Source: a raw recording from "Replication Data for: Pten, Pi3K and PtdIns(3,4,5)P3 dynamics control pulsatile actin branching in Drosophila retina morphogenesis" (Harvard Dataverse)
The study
The authors film the living Drosophila retina (pupal, inferred), mostly one projected stack a minute for about an hour. They compare wild-type eyes with pten, Pi3K21B and Rac1 Rac2 mutant eyes, Rac1 overexpression and Pi3K-CAAX clones, using reporters of junctions, F-actin, myosin II, Abi, PIP3, Rac1, Pi3K and Pten. A few other movies record laser ablation of a cell contact.

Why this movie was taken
It is one of several recordings of eyes overexpressing Rac1 (GMR-GAL4, UAS-Rac1, UAS-dicer); the file name suggests a shift from 18 to 25 C, timing unknown. Face-on confocal view, single panel. Green: Utrophin::GFP (F-actin). Magenta: Sqh::mCherry (myosin II). Overlap is white. General layout of each ommatidium: four cone cells inside two primary pigment cells, surrounded by lattice cells and bristles. 61 frames about 60 s apart, 0 to 60 min; 0.133 µm per pixel. No stimulus is recorded; exact age unknown. Stacks were z-aligned, Gaussian-smoothed and projected, so depth is lost. The eye is curved and the slab thin: dark edges, changes in visible area and fading can reflect focus drift or bleaching, and whole-field jumps are probably stage, focus or animal movement. Contrast is fixed per channel; brightness is not comparable between movies.

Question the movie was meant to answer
When Rac1 is overexpressed, how are F-actin and myosin II distributed in the retinal cells, and do their levels or the cell contacts change over an hour?

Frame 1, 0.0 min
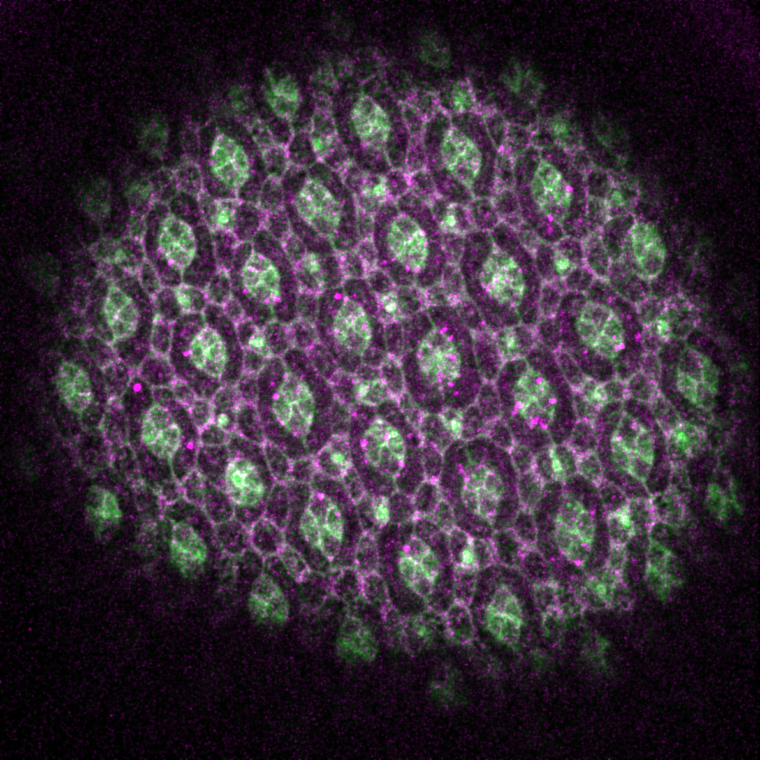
The pupal retina is an epithelium built from repeated ommatidia, seen here at its apical face. Four cone cells sit at each centre, two primary pigment cells wrap around them, and smaller lattice cells and bristle groups fill the space between units. In epithelia generally, contact length depends on a balance: Rac1 acts through the SCAR/WAVE complex (which includes Abi) and Arp2/3 to build branched actin that pushes membranes and expands contacts, while myosin II pulls on actin and shortens them. GMR-GAL4 drives extra Rac1 broadly across the retina, so this recording probes whether that balance shifts.

At the start, the basic ommatidial plan is in place: each cone group is enclosed by a primary pigment pair, whose mutual contacts show as thin lines running from the cone cluster's poles. F-actin is richest in the cone cells, spread as a mesh over their apical surfaces as well as along their borders, and in compact bristle-group spots. Primary pigment cells have little apical F-actin. Lattice-cell outlines carry both F-actin and myosin II, suggesting contractile junctions, and these small cells are crowded and irregular rather than forming a neat single-file lattice. Myosin II also gathers in bright puncta in and around some cone clusters; their identity is uncertain, possibly aggregates. Without a matched control, none of this can yet be attributed to Rac1.

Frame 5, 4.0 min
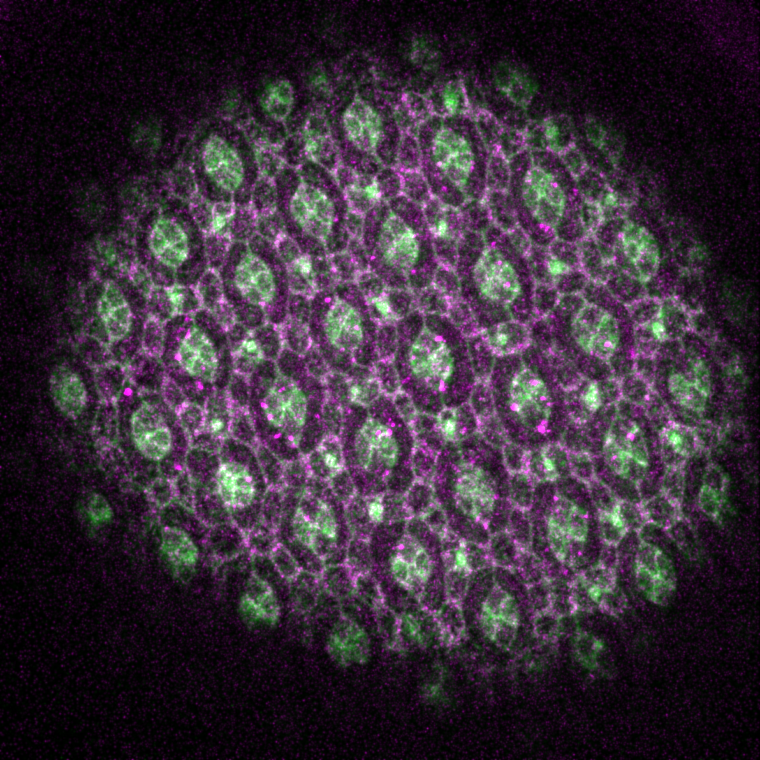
The ommatidial framework holds steady while the material inside it turns over. I can follow the primary pigment rings and most lattice-cell outlines across these four minutes without a clear neighbour exchange or a sustained change in contact length, so any effect of extra Rac1 on contacts is either already established or slower than this.

In the cone cells, the apical F-actin mesh is rearranged from minute to minute: borders between sister cone cells stand out sharply, then partly merge with mesh and local bright patches. This fits fast actin assembly and disassembly, though small focus shifts could contribute.

The myosin II puncta in and around the cone clusters are mobile, regrouping near cluster edges and poles within a minute or two. Most lack matching F-actin, which argues against contractile actomyosin foci. They may be vesicles or lysosomes holding acid-resistant mCherry, so they should not be read as tension. Lattice junctions keep both F-actin and myosin II, with no lasting change in either.

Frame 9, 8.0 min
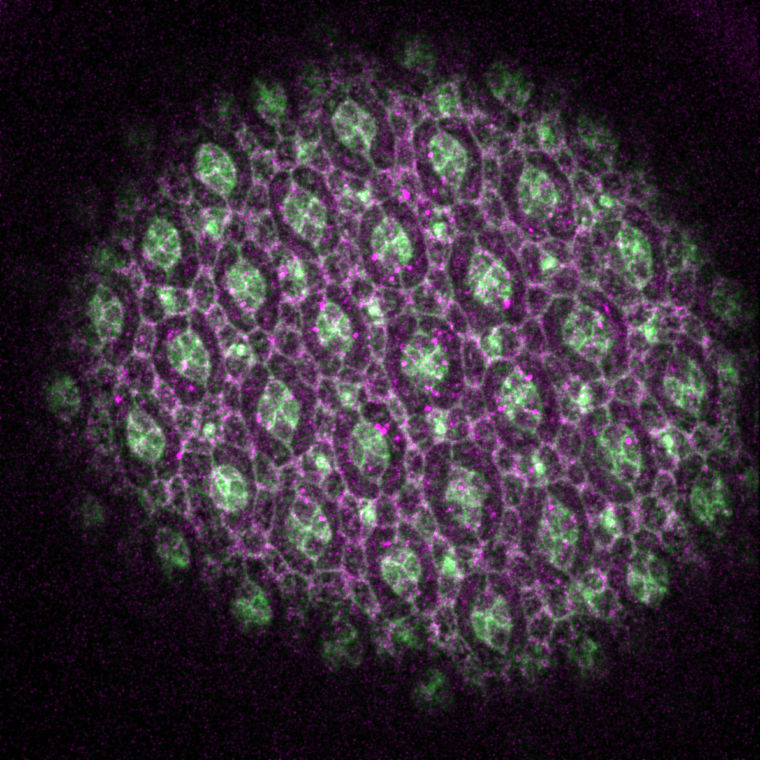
The retina keeps its cell arrangement, but its lattice cells are not static. A lattice cell between the central ommatidium and the next one enlarges its apical face from about 12 to 15 µm² between 4 and 8 minutes, while one of its contacts lengthens from about 2.7 to 3.2 µm. In other work, pupal lattice cells pulse with medial actomyosin while their contacts contract and grow (PMC12848579), so this is probably ordinary pulsing that persists with extra Rac1. Primary pigment pairs still enclose every cone group I can follow, I see no completed neighbour exchange, and lattice outlines still carry both F-actin and myosin II.

Cone-cell F-actin is not in step between ommatidia: some groups show sharp sister-cell borders while a neighbour is filled with diffuse mesh, and one near the centre alternates between the two. That favours local actin turnover over a shared focus shift, although tissue curvature could also produce such differences.

The Sqh::mCherry puncta behave differently from one group to the next. One cluster stays near one cone-group pole throughout, while beside another group large puncta give way to smaller ones scattered around the cone border and into the primary pigment cells. This still fits moving vesicles better than contractile pulses.

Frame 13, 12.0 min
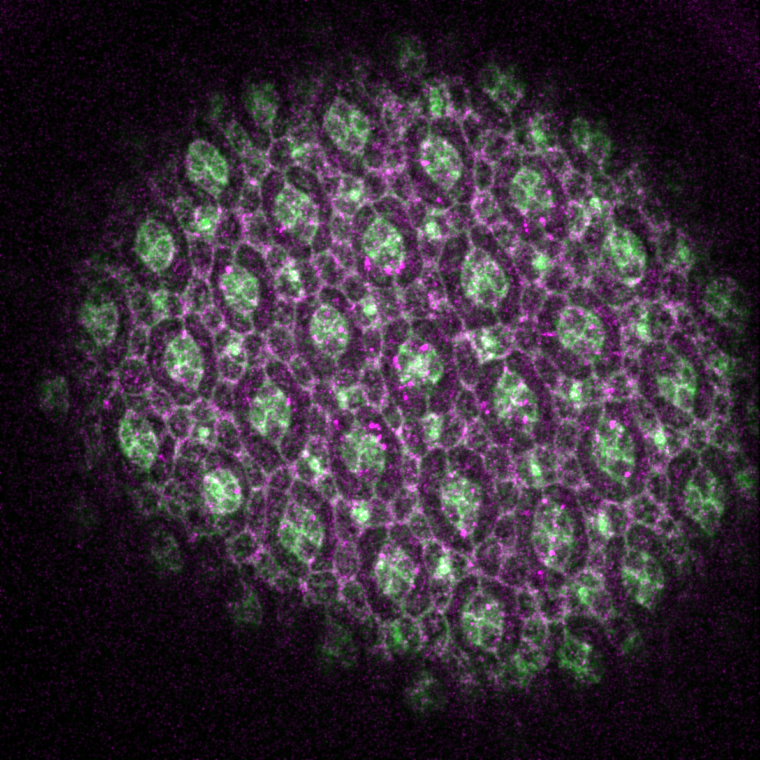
The retina is still turning over its apical actin within a stable cell pattern. Primary pigment pairs keep enclosing the cone groups, and the lattice contacts I can follow show no neighbour exchange or lasting change in length, while their outlines keep both F-actin and myosin II.

Cone-cell actin keeps switching between states. In the punctate central group, filaments radiating through the apices give way by 12 minutes to a denser patch near the middle, while other groups alternate between sharp sister-cell borders and diffuse mesh. Rac1-driven branched assembly could feed this turnover, but it is not tested here.

The Sqh::mCherry puncta in that central group spread around the cone border by 9–10 minutes, then collect along part of its edge. In the group next to it, they remain near the same pole but rearrange into several spots. Such local regrouping fits short-range vesicle movement, though not conclusively.

Peripheral ommatidia fade on one flank and become clearer on another because the whole eye drifts slowly, almost 3 µm so far, through the imaged cap, so this is not actin loss.

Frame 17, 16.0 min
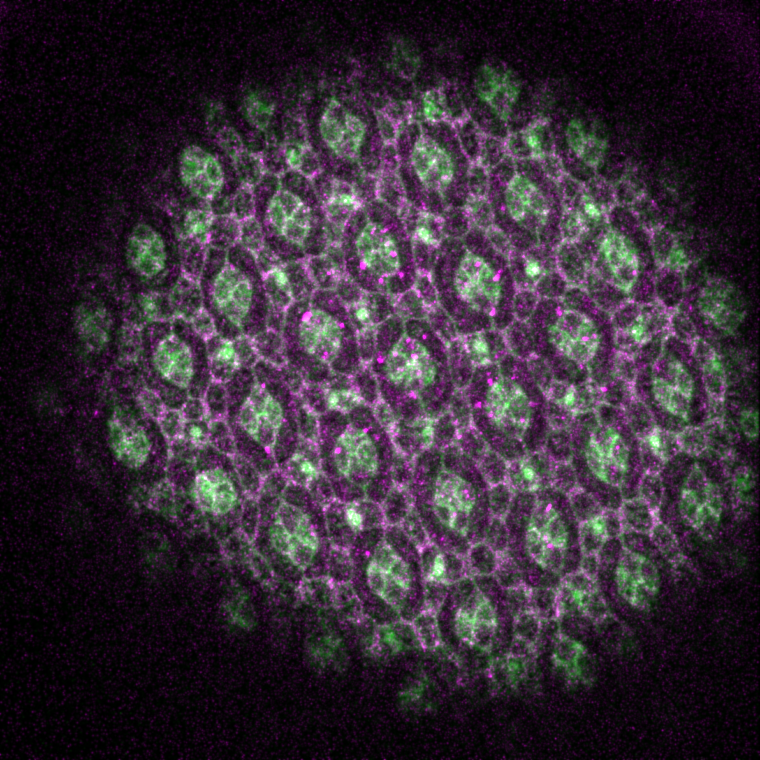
The retina keeps its neighbours while lattice-cell size, vesicle-like myosin II puncta and apical actin keep changing within it. The lattice cell beside the central ommatidium that had been enlarging reaches almost 16 µm² at 12–13 minutes and falls back to about 12 by 16. Its growth is therefore reversible, as expected of a pulse rather than of lasting remodelling. Primary pigment pairs still enclose each cone group, and I see no completed neighbour exchange.

The central cone group's dense actin patch loosens at 15 minutes, with a smaller patch back at 16, so these patches are short-lived actin assemblies.

Its Sqh::mCherry puncta spread, and one large spot sits just outside the cone border, apparently in a primary pigment cell, from 14 minutes. The neighbouring group that had kept its cluster near one pole now has puncta scattered around its edge, so that position was not fixed. Another neighbour gains a bright spot at its border by 13 minutes, which persists. Such unsynchronised redistribution without cone-group constriction still favours vesicle traffic over contractile pulses.

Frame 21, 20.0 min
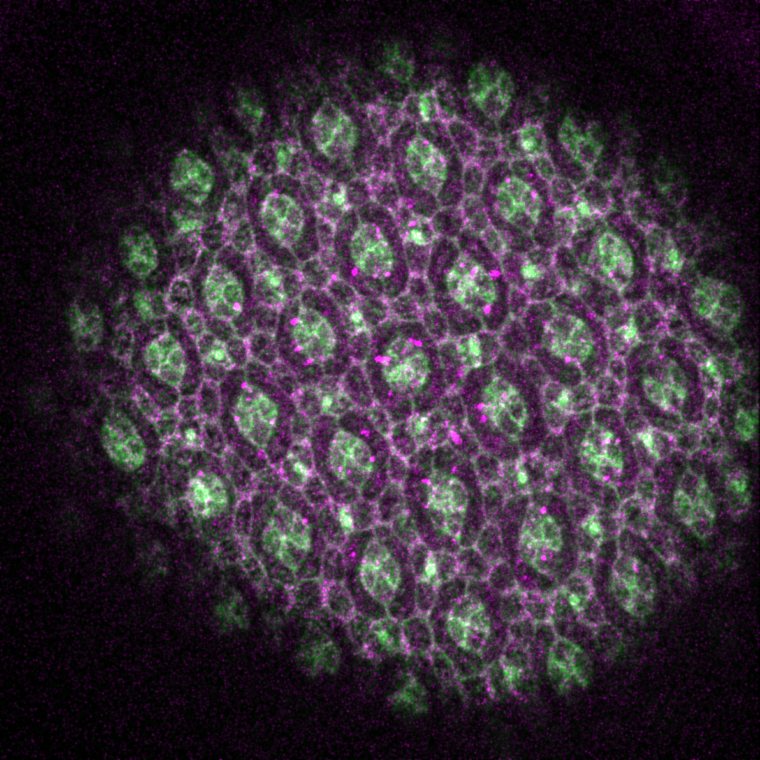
The retina still holds its cell arrangement while vesicle-like myosin II puncta redistribute more widely, now reaching the lattice. In the central group, Sqh::mCherry spots scattered over the cone apices at 17 minutes thin out by 19, and by 20 several elongated spots sit at the cone border and in the adjoining primary pigment cell. A bright spot also lies among lattice cells between ommatidia at 20 minutes, so the puncta are not confined to cone or primary pigment cells. Their stretched shapes could be tubules, paired vesicles or movement during the stack. Not all are so mobile: one group gains a spot at its cone edge at 17 minutes and keeps it there through 20.

Cone groups show no matching constriction, which again argues against contractile pulses. The central group's actin patch re-forms at 18–19 minutes and then spreads out, consistent with repeated local assembly. Lattice outlines keep F-actin and myosin II, and the contacts I can follow show no neighbour exchange or sustained length change.

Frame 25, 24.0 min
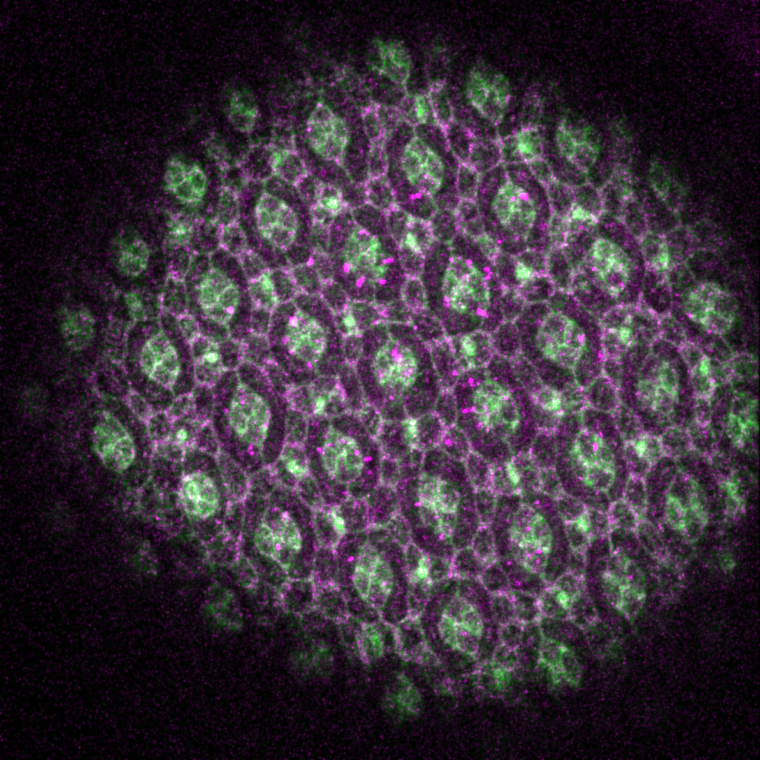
The retina keeps shuffling its Sqh::mCherry puncta while its neighbours stay fixed. In the central cone group, the elongated border spots are mostly gone by 21 minutes. Several smaller spots lie over the cone apices at 22, and one prominent spot remains there at 24. An ommatidium next to it gains a set of bright, partly elongated spots around its cones at 23–24 minutes. The bright lattice deposit lasts through 22 minutes, then breaks into smaller, dimmer spots, so lattice puncta also regroup over minutes. With depth projected away, appearance and loss may partly be vertical movement of vesicles through the imaged slab.

Cone-cell actin again changes independently between groups: two neighbours lose diffuse mesh and show clearer sister-cell borders by 24 minutes, while the central group keeps dense mesh. Primary pigment rings hold their shape, and lattice outlines keep both F-actin and myosin II.

Lattice cells also change size out of step. The cell that enlarged until 13 minutes bottoms out near 10 µm² at 22–24, with its measured contact back to about 2.2 µm, while another on the far side of the central ommatidium grows from about 14 to 18 µm² over these four minutes. Neighbours are kept, so contacts fluctuate without being exchanged.

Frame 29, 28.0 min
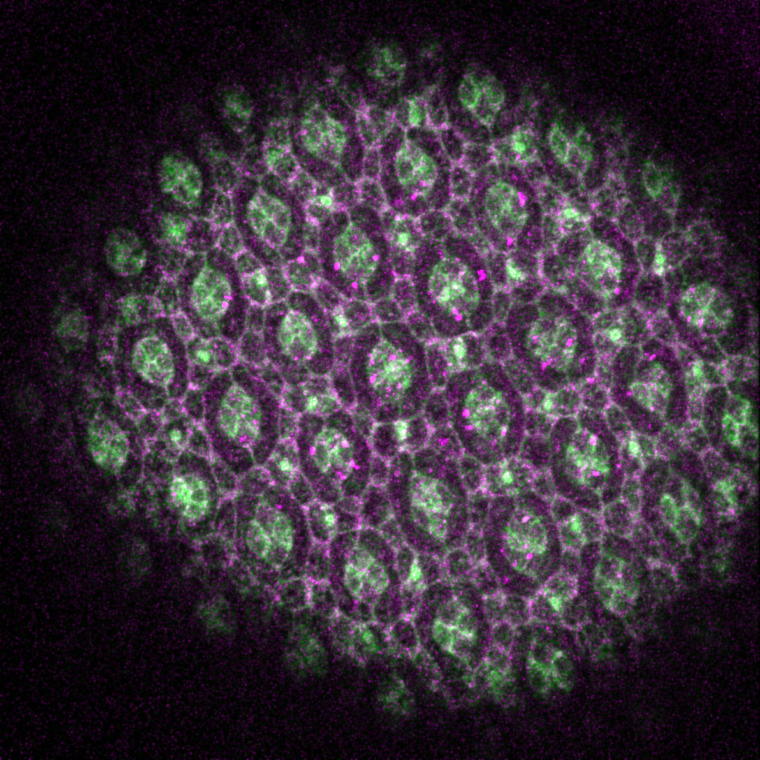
The retina keeps redistributing its vesicle-like Sqh::mCherry puncta, with neighbouring ommatidia changing in opposite directions. The central cone group's puncta gather toward one pole at 25 minutes, then spread over the apices. One neighbour fills with puncta at 25 minutes and has lost nearly all of them by 28, while another gains them around its cone border. A third carries a short-lived group near a cone pole at 26–27 minutes that is gone by 28. A lattice deposit brightens at 26 minutes and then weakens, as the earlier one did. This lack of synchrony argues against bleaching or a shared focus shift and suggests local traffic, though movement in depth remains possible.

The neighbour that loses its puncta also shows sharper sister-cell actin borders at 27 minutes, but other groups do not pair these changes consistently, so I would not link them. Cone outlines show no matching constriction. Lattice junctions retain F-actin and myosin II, with no clear neighbour exchange or sustained length change.

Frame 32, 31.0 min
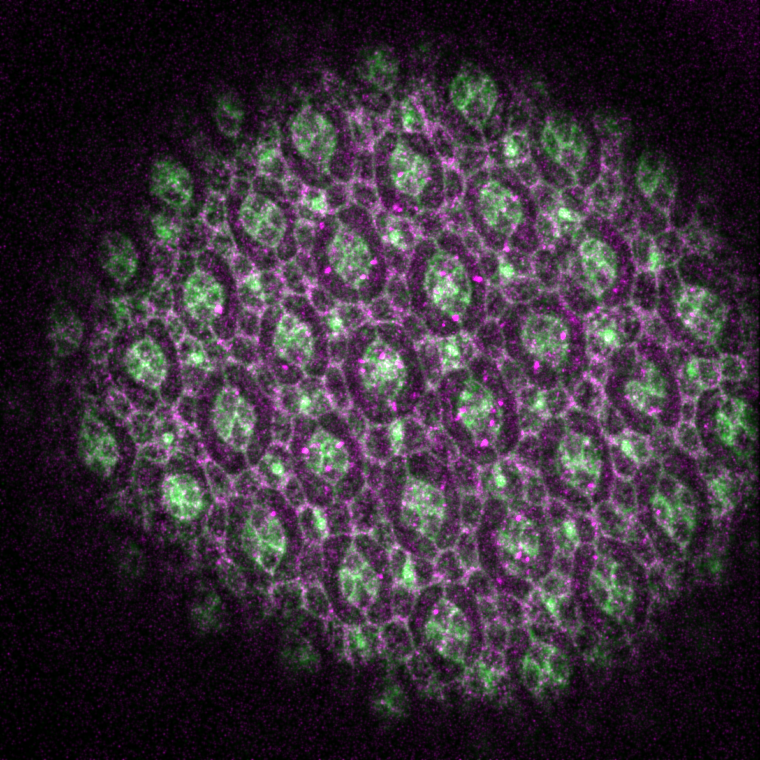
The retina keeps its cell pattern while its vesicle-like Sqh::mCherry puncta show two behaviours: some stay put and others relocate within a minute. In the ommatidium beside the central one, a large, sometimes elongated spot has been at the same side since about 15 minutes, first at the cone edge and then in the outer primary pigment cell, where it still lies from 28 to 31. Another group keeps a spot at one side of its cone border throughout, while several others at that border disappear by 29 minutes and a close pair appears at 30. Such spots may be docked or slow-moving compartments alongside mobile ones. In a further group, spots lie at the cone edge through 30 minutes but farther out, within the primary pigment ring, at 31. That could be outward movement, although one-minute sampling cannot prove they are the same spots.

Cone actin still changes locally: one neighbour's mesh thins and its sister-cell borders sharpen by 31 minutes, while the central group keeps a dense patch. Lattice contacts retain F-actin and myosin II, with no clear neighbour exchange.

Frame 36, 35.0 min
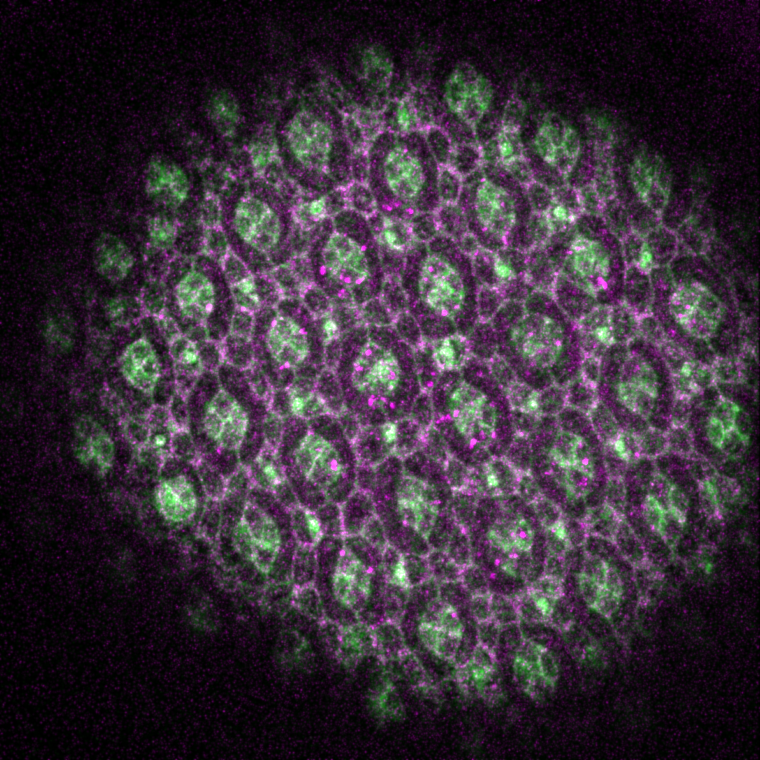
The retina keeps its cell pattern while its Sqh::mCherry puncta, probably vesicles, change from parked to mobile. In the ommatidium beside the central one, the large spot held at one side since about 15 minutes stays through 32, stretches into a rod pointing toward the cones at 33, and is gone from there by 34, when an elongated spot lies over the cone apices. Inward transport along a cytoskeletal track would fit, but one-minute sampling cannot prove it is the same compartment. So even a docked state lasting about 18 minutes is reversible.

The central group's puncta scatter around the cone border at 32–33 minutes, then several gather just beyond one pole by 35, apparently in the primary pigment cells. The cone group does not narrow there, again arguing against local contraction.

Another neighbour's sister-cell actin borders sharpen at 33, blur at 34 and return at 35, while the central group keeps dense mesh. Lattice outlines retain F-actin and myosin II, with no clear neighbour exchange.

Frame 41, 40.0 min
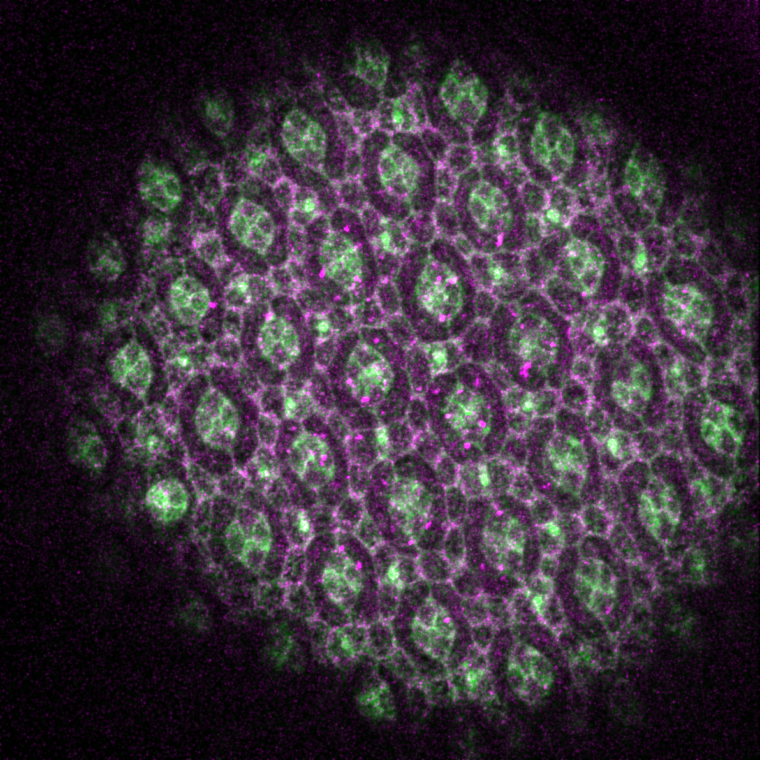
The retina keeps redistributing its probable Sqh::mCherry vesicles without changing its cell pattern. The central group's gathering beyond one pole has dispersed by 36 minutes. Puncta crowd its cone border again at 38, then thin to smaller spots and a few border spots by 40, so polar accumulation is brief. The adjacent ommatidium that had few puncta carries several bright ones over its cone apices from 37 through 40, while another gains a compact cluster near one cone pole only at 40. In a group farther out, a spot at the cone edge at 38 lies slightly beyond it, apparently in the primary pigment cell, at 39–40. Outward movement would fit, so transfers toward and away from the cones are both plausible.

Cone actin also turns over locally: one neighbour's sharp sister-cell borders give way to patchy mesh. Cone groups do not constrict alongside these changes.

Lattice outlines retain F-actin and myosin II, with no clear neighbour exchange, yet a lattice cell near the central ommatidium shrinks from about 17 to 12 µm² between 36 and 40 minutes. It had reached about 20 at 28, and one of its contacts shortens from about 2.5 to 1.9 µm, so neighbours are stable while cell size and contact length fluctuate.

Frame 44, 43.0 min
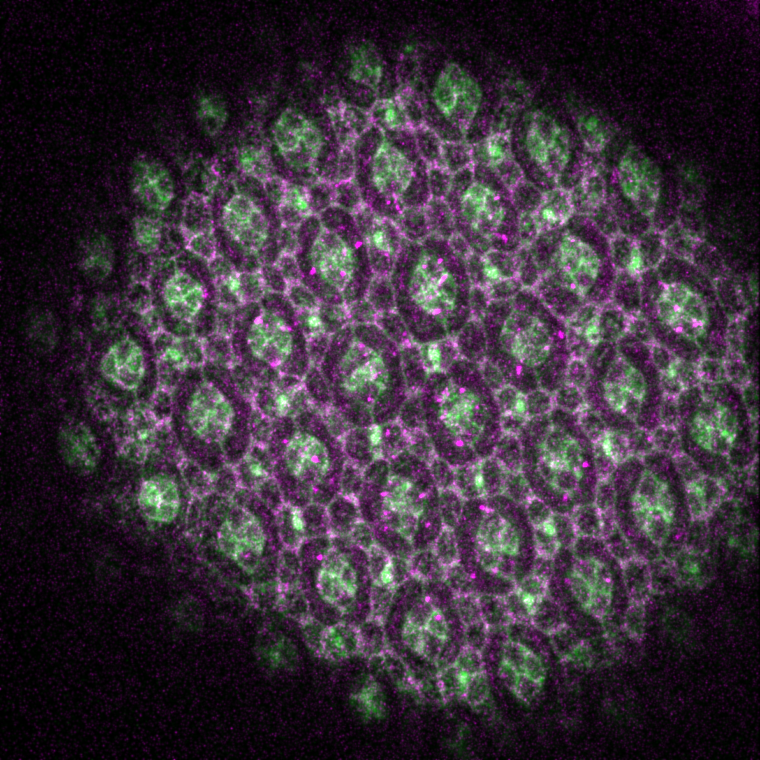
The retina keeps moving its probable Sqh::mCherry vesicles between cone borders and primary pigment cells, and this interval gives a clearer case of outward movement. In an ommatidium near the centre, a spot at the cone edge at 41 minutes is brighter there at 42, then lies well out in the primary pigment ring at 43. Spots also lie in the rings of several neighbours by 43. The compact polar cluster seen at 40 dwindles to one main spot, so it too is transient. Not every compartment is mobile: one group keeps a spot near its cone pole throughout, and another keeps one over a cone apex, suggesting docking alongside transport.

Cone actin again changes locally: two groups lose sharp sister-cell borders to diffuse mesh by 42–43, without clear constriction. Lattice outlines retain F-actin and myosin II, and I see no clear neighbour exchange or sustained contact-length change.

